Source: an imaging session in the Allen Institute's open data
# A motor cortex neuron that changed as if it were learning, in a task it could hardly fail

For 50 minutes, one neuron near the surface of a mouse's motor cortex controlled a water spout. The brighter its calcium signal, the faster the spout slid toward the mouth. The neuron changed in the way that learning should change it. At first it was active mainly while the mouse drank. By the end it was active well before the water came, and its signal in that last second had nearly quadrupled. None of the 23 other recorded cells gained nearly as much. The mouse earned water on all 245 trials.

Yet the new activity earned almost nothing. The cell's resting brightness had crept so far above the control threshold that the spout would have arrived on every trial without a single burst. The session therefore separates two things that usually go together: a selective change in a rewarded neuron, and the need for that change.

## The circuit and the task

The cells lay 120 µm deep in primary motor cortex, a depth that corresponds to upper layer 2/3. Activity in motor cortex can reflect movements of the face and tongue. In its tongue and jaw region, for example, neurons encode the direction of a lick (Mayrhofer and colleagues, Neuron, 2019).

A brain–computer interface gives one cell, the conditioned neuron, a direct effect on the world. In published work with this task, mice raise that neuron's activity within tens of trials. The increase is concentrated in the second before reward, spares most neighbouring cells, and comes with changes in local connectivity (Daie and colleagues, bioRxiv preprint, 2026).

The mouse here was a head-fixed female about six months old. She carried a Cas9 gene-editing allele, but the records name no edited gene, calcium indicator or labelled cell type, and do not say how much training she had had. Twenty-four hand-picked cells were imaged 58 times a second, for three minutes at rest and then throughout the task. Their signals include light from surrounding tissue and were not corrected afterwards for brain movement.

Before each trial the spout withdrew by 7 mm and a cue sounded. The spout then advanced whenever the conditioned neuron's fluorescence exceeded a threshold set near its resting level. If it arrived within 10 s, a lick released water. The next trial began after a pause, once the neuron's signal had stayed low for 0.2 s. The experimenter made the journey harder in eleven steps, cutting the spout's speed per unit of fluorescence 18-fold. It lengthened from 1.9 s in the first 15 trials to 5.3 s in the last 60.

The mouse typically first touched the spout 0.8 s before the water, with 1.6 mm still to go, and stopped licking 1.2 s after it. Responses below are percentage changes from each cell's resting brightness at that point in the session. A "burst" means a rise in calcium signal, since spikes were not recorded.

## The conditioned neuron was one of two lick cells

Two cells dominated the recording. The conditioned neuron rose by 13% around each drink, and a second cell by 16%. They were distinct cells: their frame-to-frame noise was unrelated (correlation 0.002), and the sizes of their responses to water covaried only weakly from trial to trial (0.17).

Neither needed water to respond. Mostly early in the session, the mouse made 50 bouts of licking between rewards, with the spout resting at her mouth. These raised the conditioned neuron by 3.8% and the second lick cell by 7.9%. The first 1.2 s of rewarded bouts from the same period raised them by about as much, 4.2% and 7.2%.

The timing differed, however. In the 0.3 s after the first lick at a nearby spout, the two cells were already up by 3% and 7%. In the first 60 trials, neither rose appreciably at the first lick of a spout still on its way. Both probably receive input related to short licks or to close contact with the spout.

The cue did not engage the conditioned neuron. Even in the last 60 trials, its signal over the first two seconds of a trial was −0.1 ± 0.3% (mean ± standard error). It stayed at rest until the mouse was about to lick, although activity at any point in the journey would have shortened the wait.

## Its burst grew and spread to the first lick

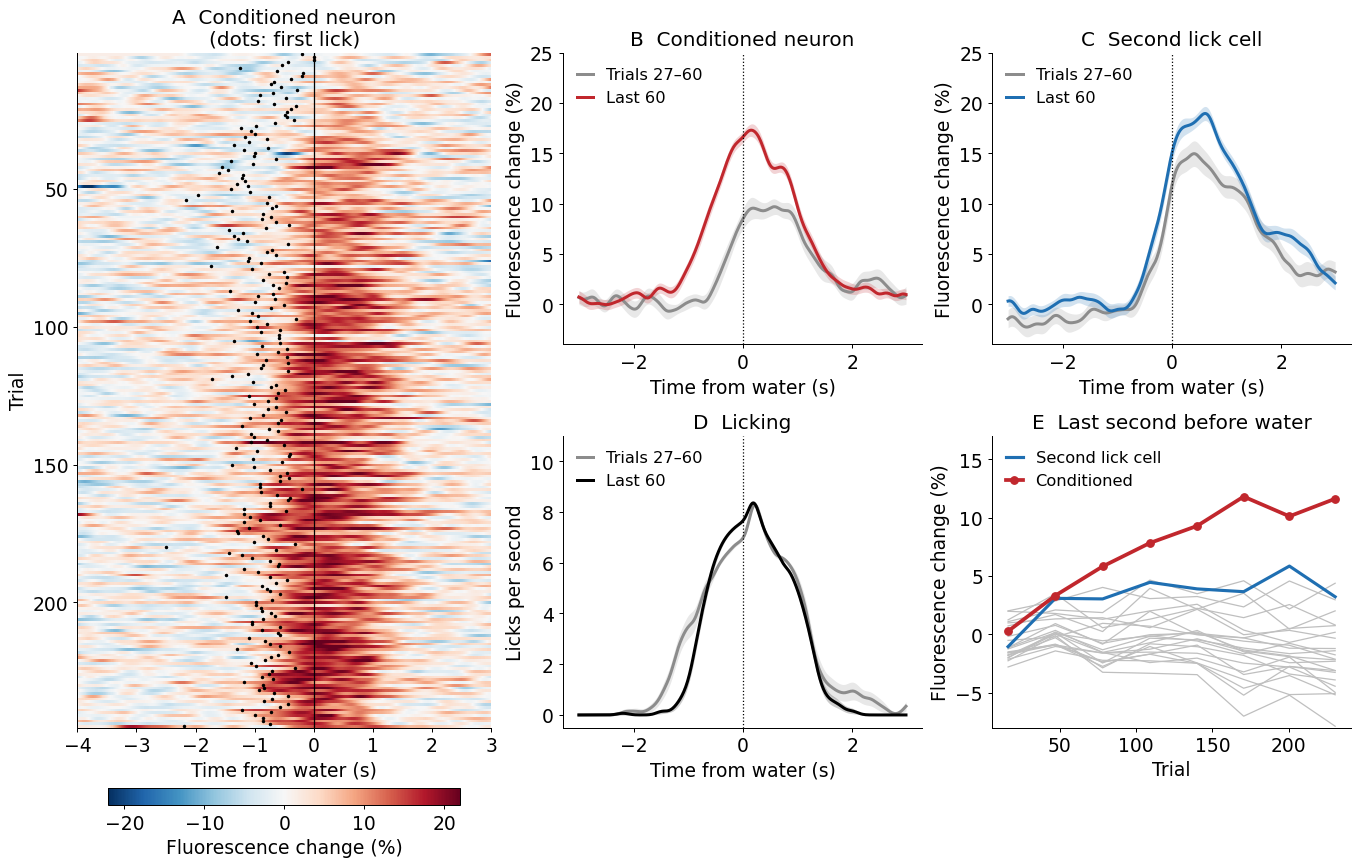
In the first 26 trials, which were very short and held fewer licks before the water, the conditioned neuron reached half its peak 0.22 s after the water. In trials 27–60 it did so 0.27 s before the water, and in the last 60 trials 0.65 s before (panels A and B). Its signal in the final second before water went from zero to 2.9% and then to 10.9%. Most of this growth took place in the first half hour.

The first step was shared with the second lick cell, but the later growth was selective (panel E). Between trials 27–60 and the last 60, the conditioned neuron gained about 8 percentage points in that final second. The next largest gain was 1.7 points, the median cell lost 1.7, and one lost 6. Counted from the first 26 trials, the contrast is smaller: 11 points against the second lick cell's 5.

That cell is the most useful comparison (panel C). After trials 27–60 its response following the water also grew, by 3.9 points against the conditioned neuron's 5.2, so some amplification was shared. But its timing barely moved, from 0.14 to 0.19 s before the water. Two cells that had risen nearly together ended the session 0.46 s apart (95% interval 0.33–0.57 s).

Over this period the mouse did not simply lick more or sooner (panel D). She made 5.7 licks in the final second in trials 27–60 and 5.8 in the last 60. Her first contact actually came later, 0.8 s before the water instead of 1.1 s, with 1.3 mm to go instead of 2.1 mm. The neuron's response to that first contact went from −1.0% to 8.8%. The second lick cell remained nearly indifferent to it, at 1.4% and then 0.7%. Among trials with the spout at a similar distance, the conditioned neuron's first-lick response still grew, from 1.8% to 8.5%.

A cell that had responded only to licks at a nearby spout thus came to respond to the first reach for a distant one, rising about 0.2 s before the tongue made contact. One plausible mechanism is stronger input from cells active at the start of the bout. Another is a rise in the cell's own excitability, which would let a weak early input make it fire. The recording cannot tell these apart.

Behaviour did change in other ways. Stray licks between trials fell from about one per second in the first 60 trials to almost none in the last 60. The shape and force of the licks were not measured, and a change in either could have recruited the cell.

## Resting brightness, not the burst, delivered the water

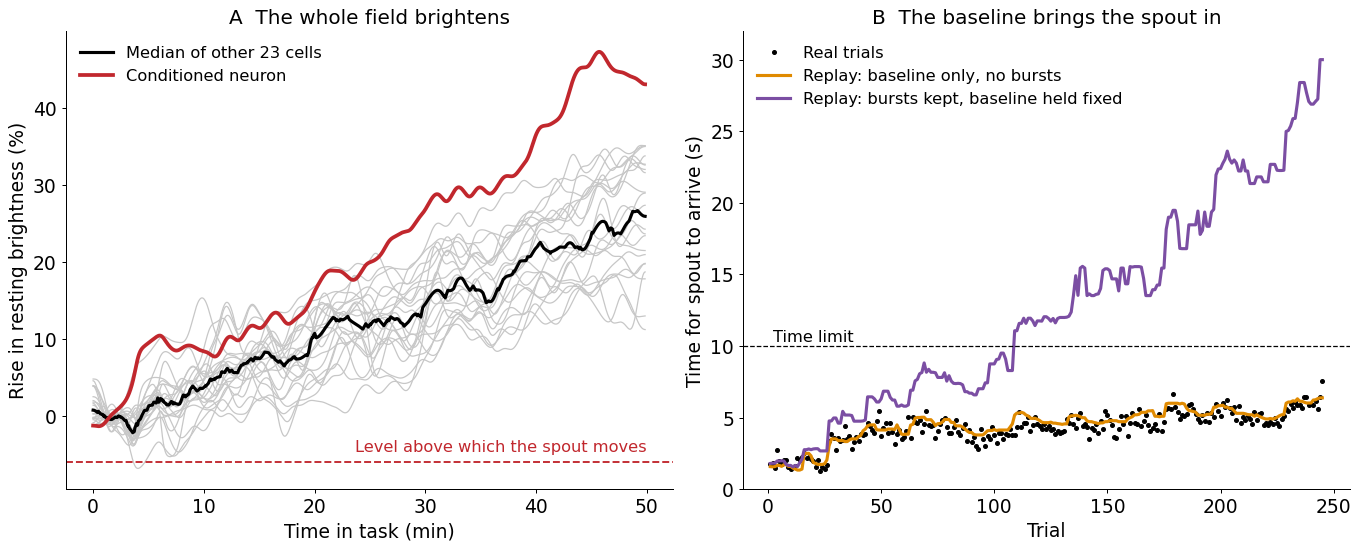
Every cell grew brighter during the task (panel A). From the first three minutes to the last five, the resting level of the other 23 cells rose by a median of 25%, with a range of 14–34%. The conditioned neuron rose by 45%, more than any other. The threshold for moving the spout never changed. The cell was already slightly above it when the task began, and by the end it rested about twice as far above threshold as its burst was tall.

The spout therefore glided in at a nearly steady speed. In the last 60 trials, the final second supplied 23% of the journey, little more than the 19% expected from constant motion. In the published experiments, most of the movement comes in that second. Here 62% of the burst still fell after the water, when it could move nothing.

Replaying the cell's signal through the rule that moved the spout shows what mattered (panel B). The intact signal reproduces the real arrival times to about 0.1 s. The slow baseline plus imaging noise, with every burst removed, still succeeds on all 245 trials and takes only about 0.3 s longer. With the bursts kept but the baseline held at its starting level, only 108 trials succeed, and none of the last 60. Even a cell with no bursts that merely brightened like its median neighbour would have succeeded on 238, though about 2.5 s more slowly.

These replays leave out how the mouse and the experimenter would have reacted to failure. They do show that a perfect score under an 18-fold harder rule is no evidence of skill in this session.

The cause of the brightening is unknown. Noise grew as expected if more photons were arriving, which argues against a change in detector gain, and the estimated focus drifted by only 1–2 µm. Because all the cells shared it, a slow change in the optics or the indicator is the likeliest explanation. The conditioned neuron's extra rise saved about 2 s a trial, far more than its bursts did. It could be a real increase in steady firing, which this task would have rewarded, or just the largest of 24 uneven drifts.

## Cells took turns around each drink

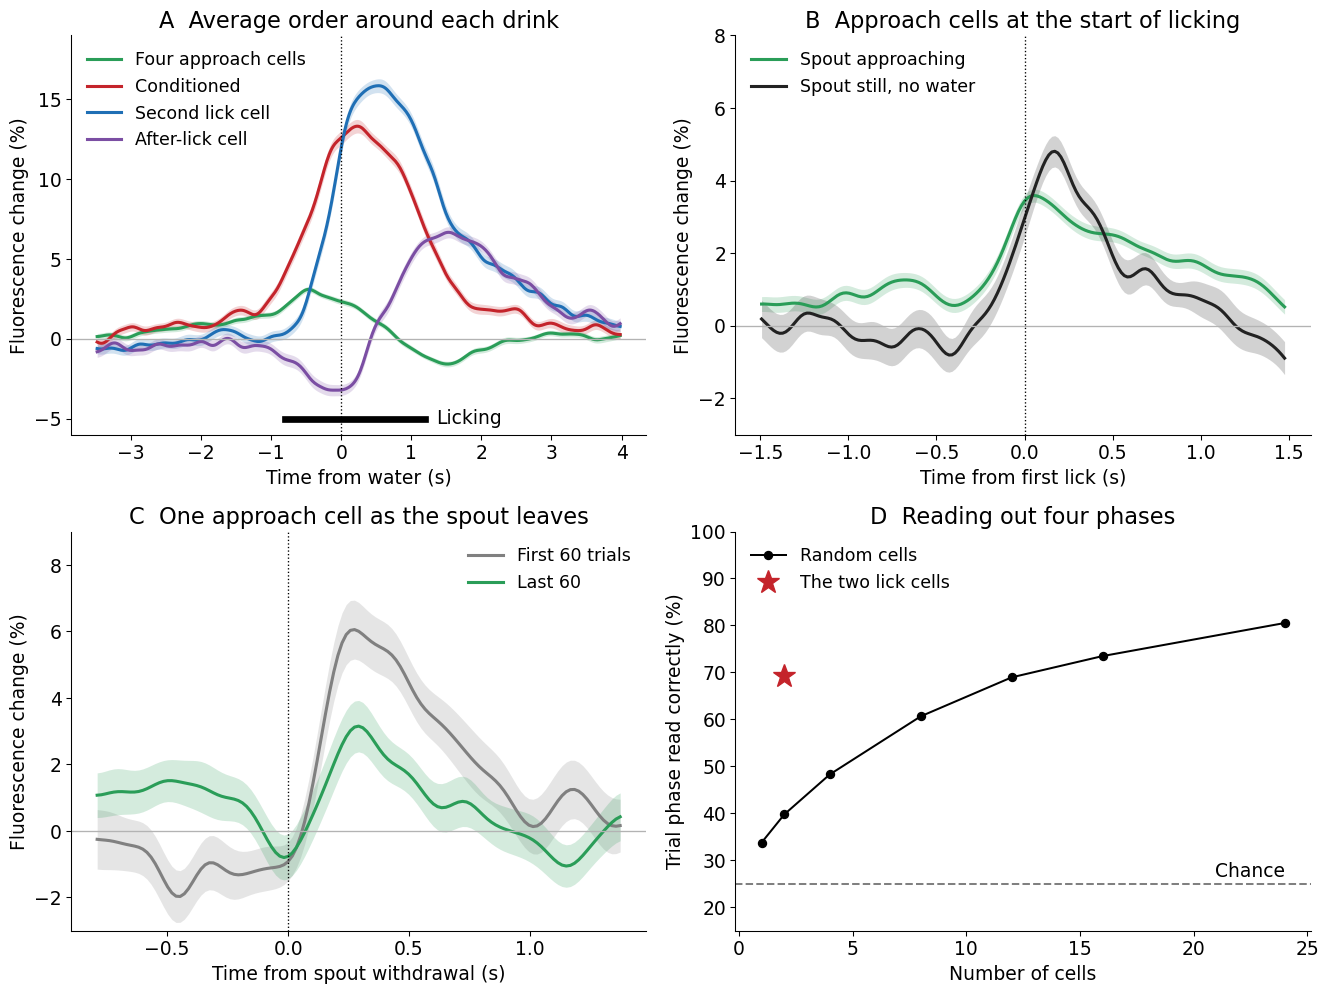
Twenty-three of the 24 signals followed the timing of the water more closely than they did when shifted at random in time. Most of these changes were small, and only three cells rose by more than 4% on average.

Averaged over the session, the clearest responses came in sequence (panel A). Four "approach" cells peaked first, at 2–4%, between 0.5 and 0.2 s before the water. The conditioned neuron peaked 0.2 s after the water and the second lick cell 0.5 s after. Last came an "after-lick" cell, which dipped as the mouse reached for the spout and then climbed to 7% at 1.5 s, just after licking stopped. These four stages kept the same order in odd and even trials, but the conditioned neuron peaked ahead of the second lick cell only after the first 60 trials or so.

Two seconds from first peak to last is far too long for a simple chain of synaptic delays. The order more probably follows the stages of the act: reaching for the spout, licking, and finishing the drink. That the last cell relates to swallowing or closing the mouth is a guess.

## The approach cells marked the start of licking and the spout's departure

The four approach cells did not need an approaching spout (panel B). They rose just before the first lick and peaked as the tongue made contact, averaging 3.4% over the next 0.3 s. When the mouse began licking a motionless spout between rewards, they rose by 4.4%.

Three of them also brightened reliably when the spout withdrew before each trial, by about 2–3.4%, even on the 199 trials with no licks around the withdrawal. The fourth gave a marginal response of about 1%. No other cell responded reliably, and the conditioned neuron changed by only 0.5%.

A movement of the face or jaw, made both when starting to lick and when the spout leaves, would explain the two responses, though touch or sound could contribute. These cells are also active at the moment to which the conditioned neuron's burst spread, which makes cells like them a candidate source of its new early input. No connection was measured.

The strongest of them began to respond about 0.1 s after withdrawal and peaked near 0.3 s (panel C). Its peak fell from about 6% in the first 60 trials to about 3% in the last 60. Over the same period its response before the water held up, at 2.5% and then 3.8%, so the cell was not simply fading. This looks like habituation, of the cell or of the mouse's reaction, to an event that brings no water, although the withdrawal also became more predictable as the pauses between trials shortened. The other three cells showed no consistent decline.

## Two cells reported the trial as well as the other 22

Single trials could be read from this small population (panel D). The test was to tell apart four periods, each 0.8 s long: just after the cue, just before the water, drinking, and after drinking. Chance is 25%. On trials held out from training, one random cell gave 34% correct, eight gave 61%, sixteen gave 74% and all 24 gave 81%.

The information was unevenly spread. The two lick cells alone reached 69%, while the other 22 together reached 64%. For the simpler question of whether the mouse was licking in a given half second, where chance is 50%, the conditioned neuron alone scored 80% and the whole population 85%.

A few strong cells therefore sat among many weak ones, and their staggered timing probably explains why two could distinguish four periods. The figures for the weak cells deserve caution, because a readout can also exploit brain movement.

## Some cells dimmed, but dimming need not be inhibition

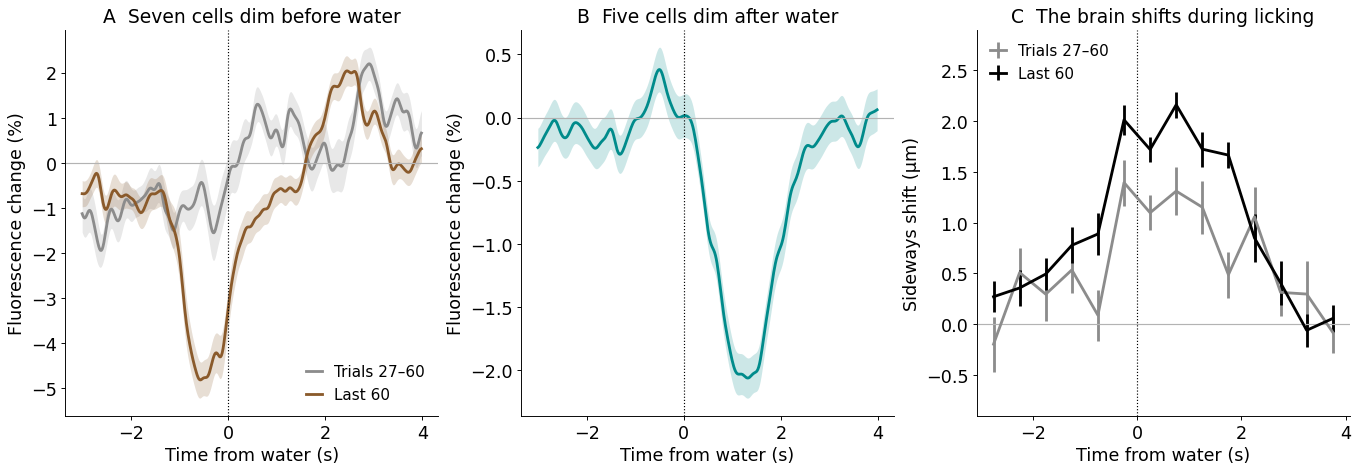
Eight cells dimmed clearly in the second before water, and several more slightly. One of the eight was the after-lick cell. The other seven dipped together, by 1.0% in trials 27–60 and by 4.2% in the last 60 (panel A). It is tempting to read this as growing inhibition around a strengthening neuron, but the dip was already 2.1% in the first 26 trials.

Several observations point to mechanics instead. The dip set in abruptly just before the tongue first touched the spout. The signal rippled at the rhythm of licking. The same cells dimmed by about 2% within a tenth of a second of the spout's withdrawal, which is fast for a fall in calcium. The brain also shifted sideways during licking, by 1.0 µm early and 1.7 µm late (panel C). Brain movement is a known source of false signals in awake imaging (Ryan and colleagues, Journal of Physiology, 2020). Against this reading, the measured shift outlasted the dip and did not predict it, and the dip deepened while the tongue's reaches shortened. Local tissue deformation at the start of licking is my best guess, but real suppression remains possible.

Five cells dimmed later and more slowly, by 1–3% between one and two seconds after the water (panel B). Two were approach cells, and one also belonged to the early-dimming group. Their smooth fall and recovery look more like a pause in ongoing firing during drinking, though changes in blood volume or surrounding tissue could contribute.

Could movement also have produced the conditioned neuron's new response? It may explain a part, since the new rise began at the same moment as the dip. Displacement, measured coarsely about once a second, predicts about 1 point of the 8-point growth before water, and fluctuations shared with all the other cells predict less than 1. At the first lick itself, shared fluctuations could explain 3–4 of the 10 points. But the two changes developed at different times. The conditioned neuron had made three quarters of its gain by trial 140, whereas the dip did most of its deepening afterwards.

## What the session suggests

In this one mouse, a lick-related neuron extended its activity to the first reach for the approaching spout while a similar cell kept its timing. That resembles the published signature of learning in this task: a sparse increase just before reward, with little change after the cue. Here it appeared with no failed trials, and the whole burst saved only about 0.3 s per trial.

One interpretation is that the circuit strengthens activity that reliably precedes reward, whether or not that activity is needed. That rule alone would not explain why the approach cells changed so little. The conditioned neuron's small real effect on the spout, or its rising baseline, may have singled it out. Alternatively, the cell may have changed for reasons unrelated to its control of the spout, such as a change in how the mouse reached for it. With only two strong lick cells in the sample, coincidence cannot be dismissed. A session in which the spout follows a recorded path, independent of the neuron, would distinguish these possibilities.

